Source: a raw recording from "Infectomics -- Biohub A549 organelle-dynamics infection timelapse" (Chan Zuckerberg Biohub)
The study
The archive films live A549 human lung adenocarcinoma cells carrying a fluorescent organelle reporter, uninfected or infected with Zika or dengue virus, on the Mantis label-free and light-sheet microscope. With this marker there are 12 uninfected, 12 dengue (MOI 5) and 6 Zika (MOI 5) fields.

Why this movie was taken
It is one uninfected control field, well B4, with no virus or vehicle added, for comparison with infected wells. Top panel: fluorescence, green = SEC61B (endoplasmic reticulum), magenta = mCherry viral infection sensor. From general knowledge, not the record, such sensors are anchored in the ER and enter the nucleus once cut by the viral protease. Bottom panel: label-free phase of the same field, one plane. 50 frames, 30 min apart, from 4 to 28.5 h after the plate's other wells were infected (taking the archive's time as the first frame); 0.170 µm per pixel. Fluorescence is a projection that may not span the whole cell depth, shown at fixed contrast with gamma 0.7; bright parts can saturate. Bleaching, drift and focus are uncorrected. Other B4 fields may overlap this one. The field was not chosen for any event.

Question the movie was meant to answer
Without virus, how do the ER marker, the sensor's distribution and the cells' appearance behave over about a day?

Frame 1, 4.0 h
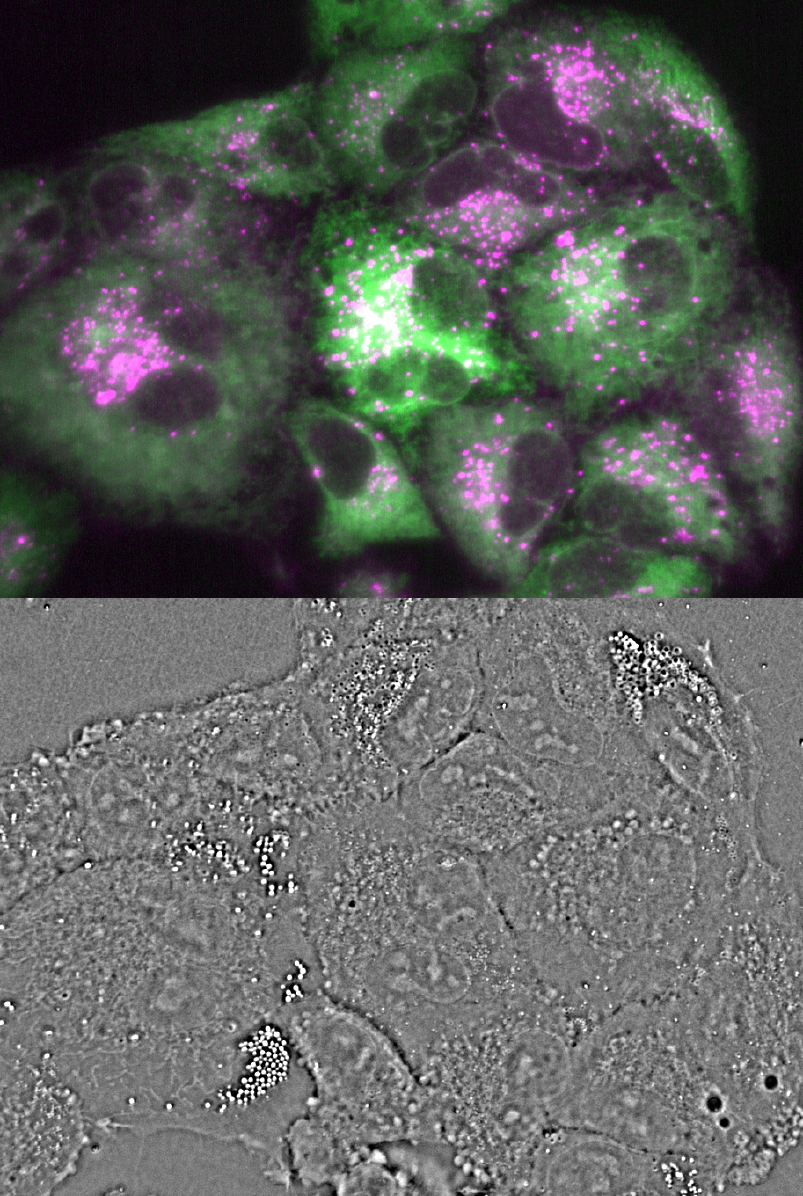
These A549 cells, an epithelial line from a lung adenocarcinoma, grow as a spread sheet with a free edge, and the movie asks how their ER and an uncut viral sensor behave for a day without virus. SEC61B belongs to the SEC61 channel that passes new proteins into the ER, so its reporter marks a membrane system continuous with the nuclear envelope. Here it fills the cytoplasm, thins toward the margins and rims several nuclei. Its level differs widely between neighbours, most likely from unequal reporter expression, and one very bright central cell may be saturated.

With no viral protease present, the sensor should stay out of nuclei, and they are indeed dark compared with the cytoplasm. Yet most sensor signal sits in puncta clustered beside the nucleus rather than in an ER-like network. These are probably lysosomes or late endosomes, where mCherry resists degradation after its carrier protein is turned over; Golgi-associated or aggregated sensor is also possible. Puncta are therefore part of the uninfected baseline.

In phase, the cells are flat and attached, with clear nucleoli in interphase nuclei. Some appear to hold two or lobed nuclei, common in tumour lines. Several carry packed refractile granules, perhaps lipid droplets or lamellar body-like vesicles.

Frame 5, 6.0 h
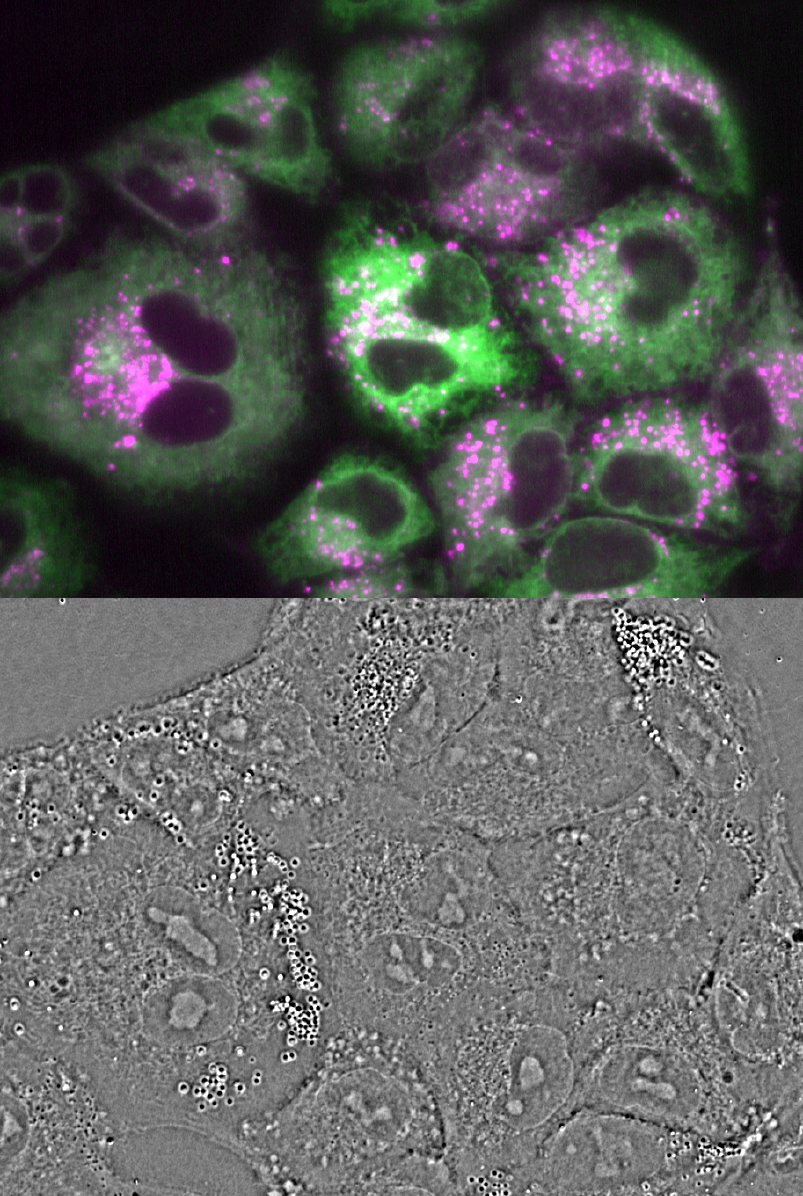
The cells keep repositioning their organelles without dividing or dying, so movement is part of the uninfected baseline. The small SEC61B-rich cell wedged between the brightest cell and the large binucleate one shows this best: between 4 and 6 h its puncta swing about 130 degrees around the nucleus, from one side to past its base, as the cell shifts and changes shape. Microtubule motors clustering these vesicles around a reorienting centrosome would explain this, but no centrosome marker is present.

Refractile granules first sit in separate clumps along the margin of the large binucleate cell and then string out along its border with the brightest cell. The upper ones overlap the neighbour above, so not all need belong to the binucleate cell. Its sensor puncta stay on the other side of its nuclei, so the granules are a different compartment, plausibly lipid droplets.

Nuclei deepen their notches, one facing its puncta, and the cell above the binucleate one already has a C-shaped nucleus curled around a pocket of sensor puncta. Nuclei also look darker and the ER rim and peripheral network crisper, but phase sharpened too, so focus probably contributes. The sensor remains outside nuclei, as expected without viral protease.

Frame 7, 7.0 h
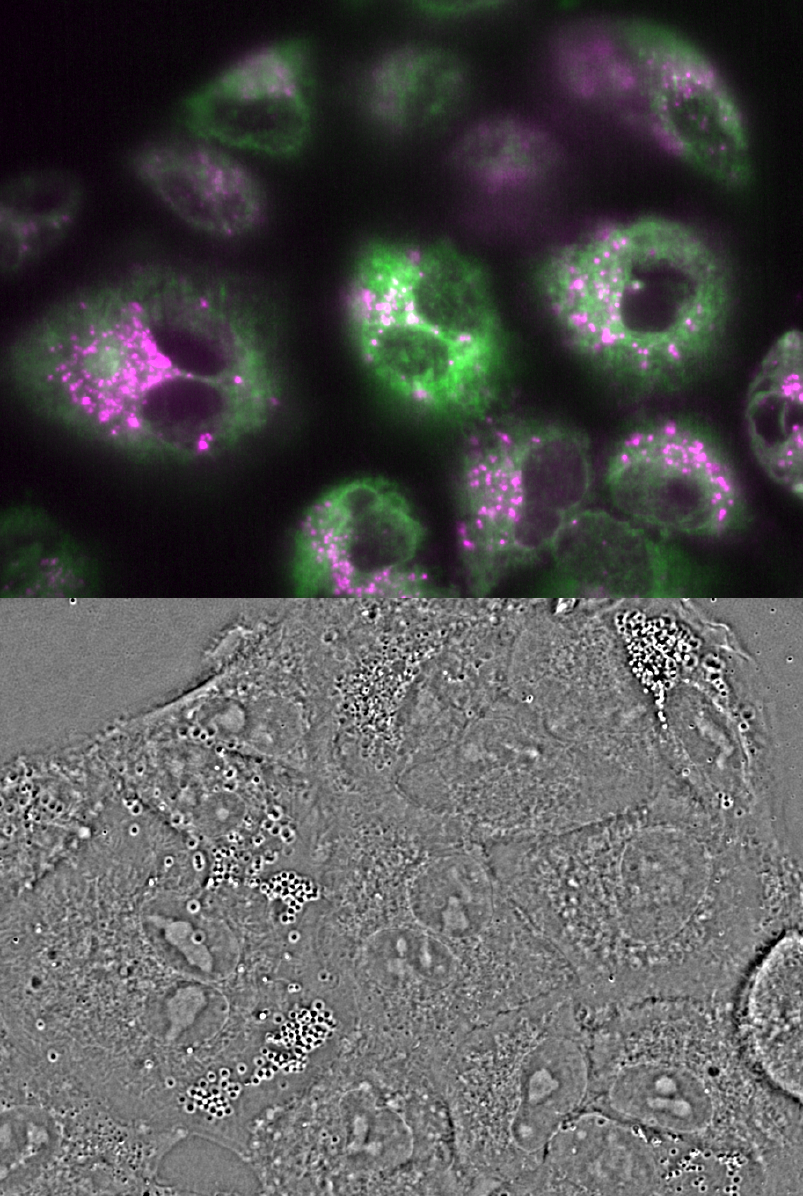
One cell at the right border has pulled in and rounded up. It is still spread at 6.5 h, but by 7.0 h it has a smooth, highly refractile, curved edge. Loss of focal adhesions and cortical actomyosin tension, as in mitotic entry, would round a cell this fast. Its SEC61B signal still outlines dark, lobed spaces and no condensed chromosomes can be made out, so mitosis is probable but unproven; detachment or early death remains possible.

Its neighbours have not retracted. Phase shows them still spread and in contact, although their peripheral ER seems to vanish and ER mesh now overlies several nuclei. The fluorescence focus has most likely moved to a higher level, and other wells of the plate, infected or not, fade at the same time point, so this is neither ER loss nor sensor entering nuclei.

Along the binucleate cell's border, the granule string splits by 6.5 h and gathers into two compact clumps, suggesting continued transport or clustering of these vesicles.

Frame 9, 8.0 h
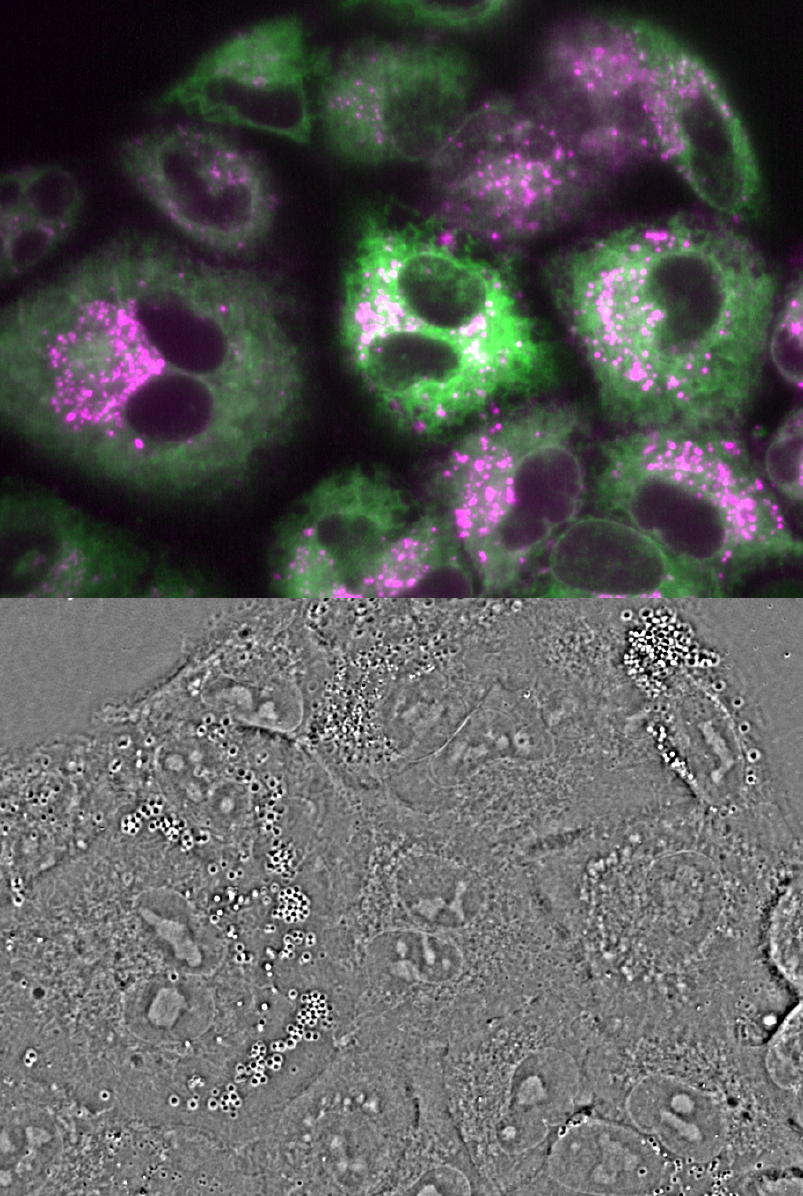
The rounded cell at the right border has divided, which settles the earlier doubt in favour of mitosis. One smooth body at 7.0 h has become two by 7.5 h, so rounding to cleavage took no more than about an hour. An actomyosin ring would drive this furrowing, and the dark spaces in the ER at 7.0 h were probably zones from which chromosomes excluded membrane. Both daughters carry SEC61B and sensor puncta, so each inherits both compartments. By 8.0 h each shows an ER-lined dark space, consistent with a re-forming nucleus, but neither has yet flattened.

The interphase neighbours show peripheral ER mesh and dark, rimmed nuclei again. This recovery supports the focus explanation for their apparent loss at 7.0 h, and the sensor is still outside nuclei.

Along the binucleate cell's border, the two granule clumps rejoin as a chain at 7.5 h, then loosen into smaller clusters and single granules. Their clustering is therefore reversible, probably reflecting transport and transient contacts.

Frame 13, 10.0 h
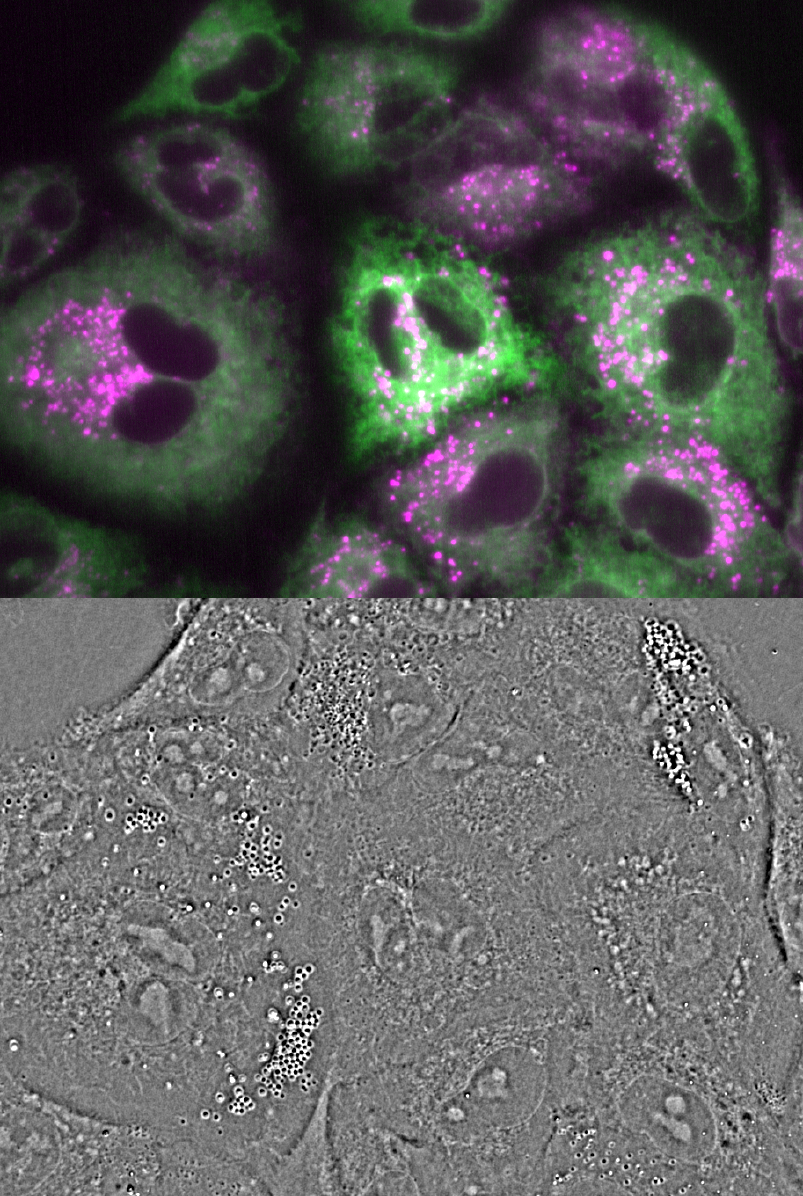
The brightest cell turns its two nuclei within an otherwise attached cell body. Stacked at 8.0 h, they narrow and the line joining them turns by about 70 degrees, so they lie almost side by side by 10.0 h, while sensor puncta spread into the gap between and around them. Dynein, kinesin or actin pulling on the nuclear envelope could rotate them, and the puncta probably follow the reorganised microtubules. The surrounding ER stays continuous, so it remodels around the nuclei rather than breaking up.

At the right border, the daughters lose their smooth, refractile outline from about 8.5 h. A flat cell with puncta and a dark nucleus borders the sheet there by 10.0 h, consistent with at least one daughter re-forming adhesions and spreading.

Below the brightest cell, the small SEC61B-rich cell whose puncta turned during the first hours withdraws, leaving a pointed trailing process, so cells also shift within the sheet. At the sheet's free edge the bare gap keeps narrowing as cells spread into it. The border granules regroup opposite the binucleate cell's puncta. The sensor still stays outside nuclei; ER mesh over some nuclei at 9.0 h is transient, probably focus.

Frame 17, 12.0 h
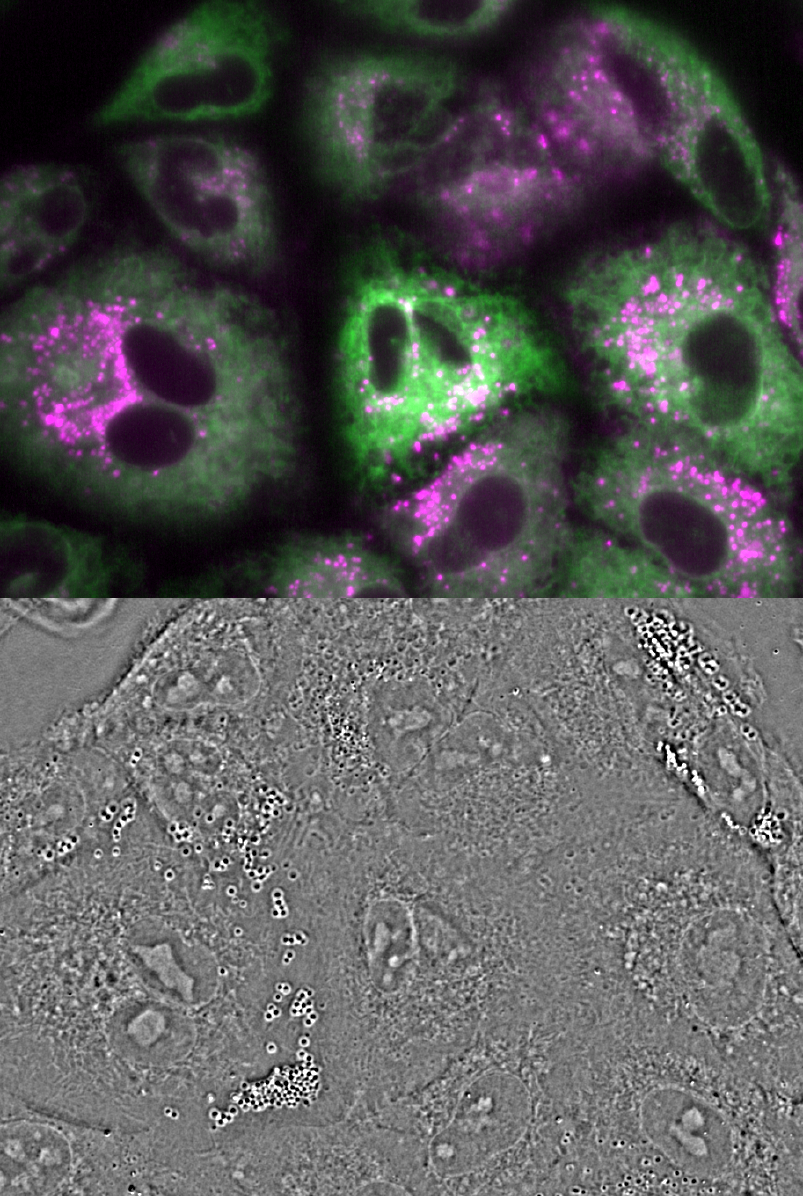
The cell to the right of the brightest one folds its nucleus and then partly relaxes it. A shallow notch facing its puncta at 10.0 h deepens until SEC61B signal nearly sets off a small lower lobe at 11.0 h. By 12.0 h the lobes look broadly joined again, and phase shows one nuclear outline. This reversal argues against nuclear division. Microtubule or actin forces from the puncta side may be denting a soft envelope, although ER lying above or below the nucleus at changing focus could exaggerate the cleft.

In the brightest cell, the puncta leave most of the gap between the nuclei and collect below them. A narrow SEC61B-rich seam remains, so vesicles and ER can rearrange separately.

The binucleate cell's puncta pack closer to its nuclei, while the refractile granules at its border form a lower cluster with a trailing string. The pointed process below the brightest cell is gone by 10.5 h, consistent with the tail of a cell moving out of view. No sensor accumulates in nuclei; the blurred puncta in the upper sensor-rich cells are probably defocused.

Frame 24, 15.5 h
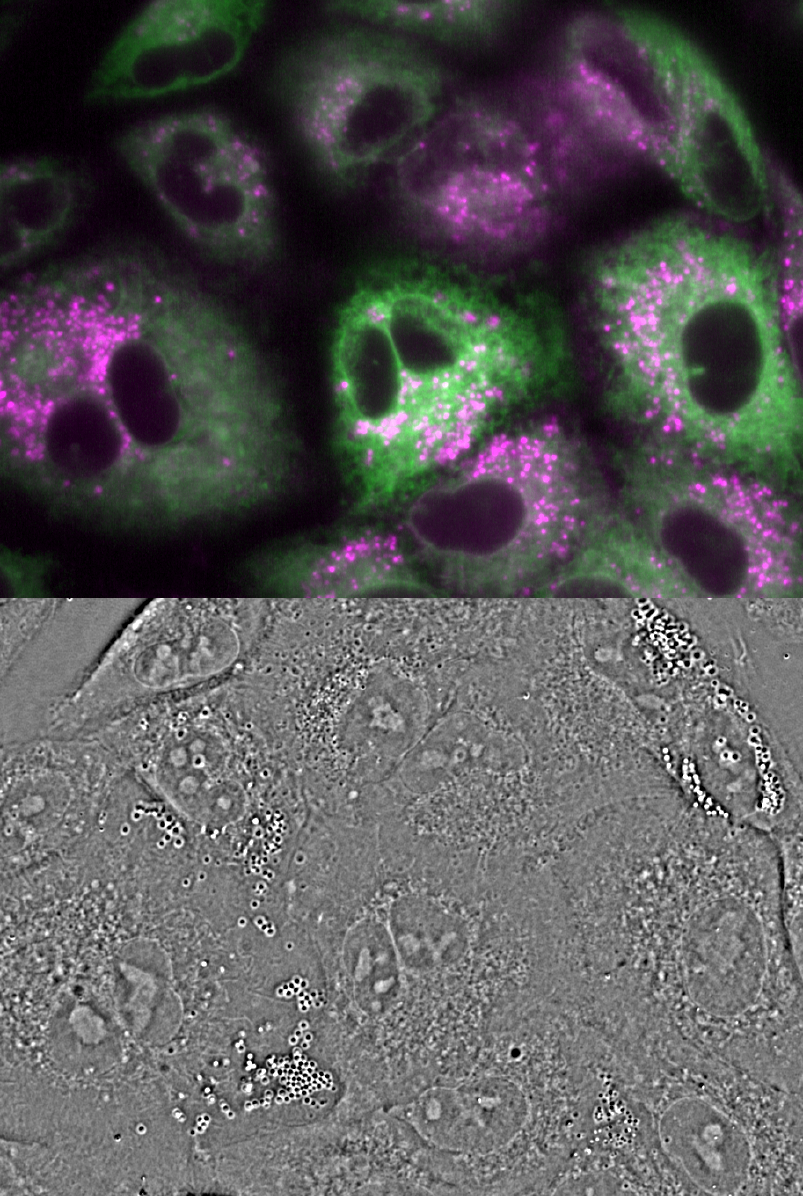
Several cells reorient their nuclei and vesicles without dividing. In the small cell now directly below the brightest one, a different cell from the one that turned its puncta in the first hours, the nucleus lies obliquely beneath its puncta and is pinched at the waist at 12.0-12.5 h, with SEC61B signal nearly separating two lobes. By about 14.0 h it lies nearly horizontal and the lobes have rejoined, while the puncta sweep over its top toward the other side, where they stay. Such coordinated turning again suggests centrosome and microtubule repositioning, and the reversal shows that this nucleus was deformed, not dividing. The large binucleate cell swings its stacked nuclei toward a side-by-side arrangement, and their nucleoli turn with them, so whole nuclei are moving.

The previously folded nucleus keeps a broad, rounded outline, but a short SEC61B-positive prong is visible at its notch from about 13.0 h, probably an envelope invagination, so the fold has only partly relaxed.

Curved refractile folds appear along the granule-rich border at changing positions from 12.5 to 14.5 h, then vanish. They are probably actin-driven membrane ruffles; 30-minute sampling cannot show whether one wave travels or new ones form.

The sensor still shows no nuclear accumulation; faint nuclear haze stays below cytoplasmic signal.

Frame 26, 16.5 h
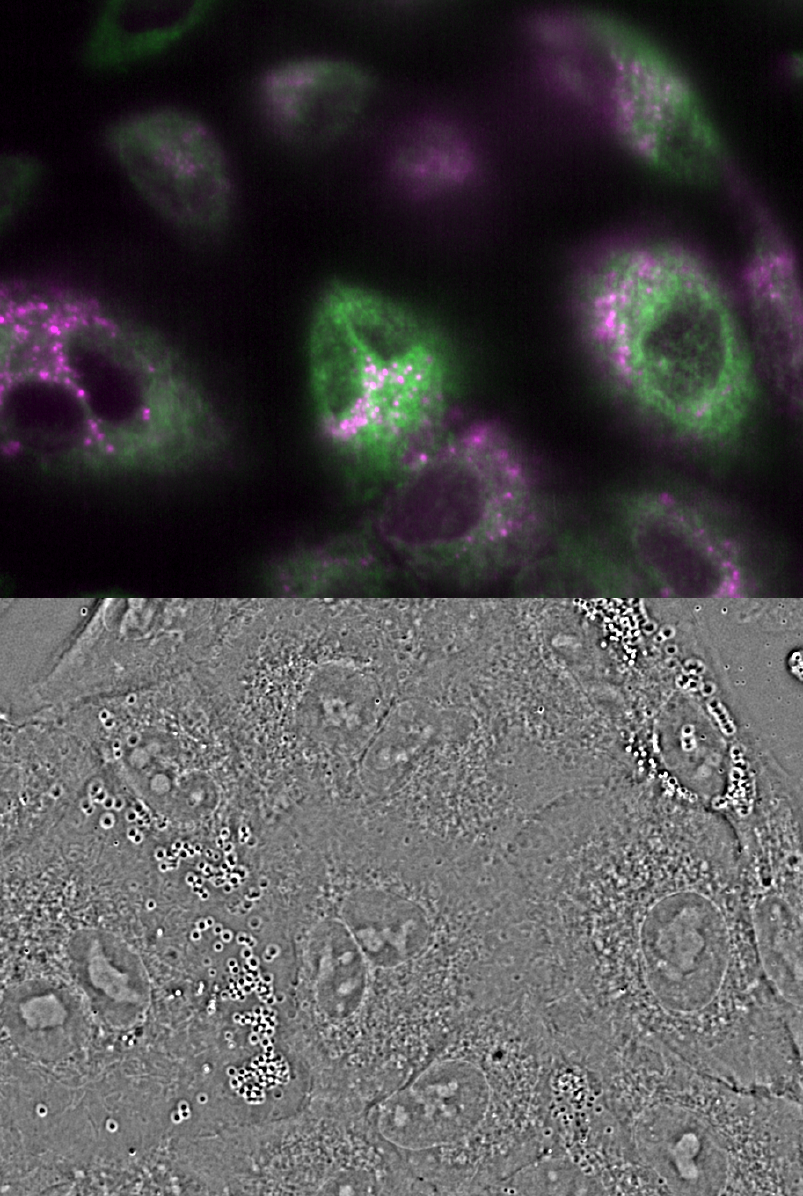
The cells stay spread and their nuclei intact, so the apparent collapse of peripheral ER at 16.5 h is not retraction or ER breakdown. As at 7.0 h, the fluorescence has most likely focused higher, above the thin margins, leaving only the thicker perinuclear regions. The once-folded nucleus now lies behind SEC61B mesh, consistent with ER and envelope on its upper surface. The binucleate cell's nuclei stay dark between sharp puncta, suggesting that they stand taller.

The SEC61B prong in the once-folded nucleus persists at 16.0 h, and a bright spot remains near that site at the higher level. This supports an envelope invagination extending through depth, though the overlying mesh could contribute.

Along the granule-rich border, the lower cluster gathers its stragglers by 16.0 h, then stretches into a column approaching the upper group by 16.5 h, probably through continued vesicle transport. No sensor builds up in nuclei, although the last frame tests this less well.

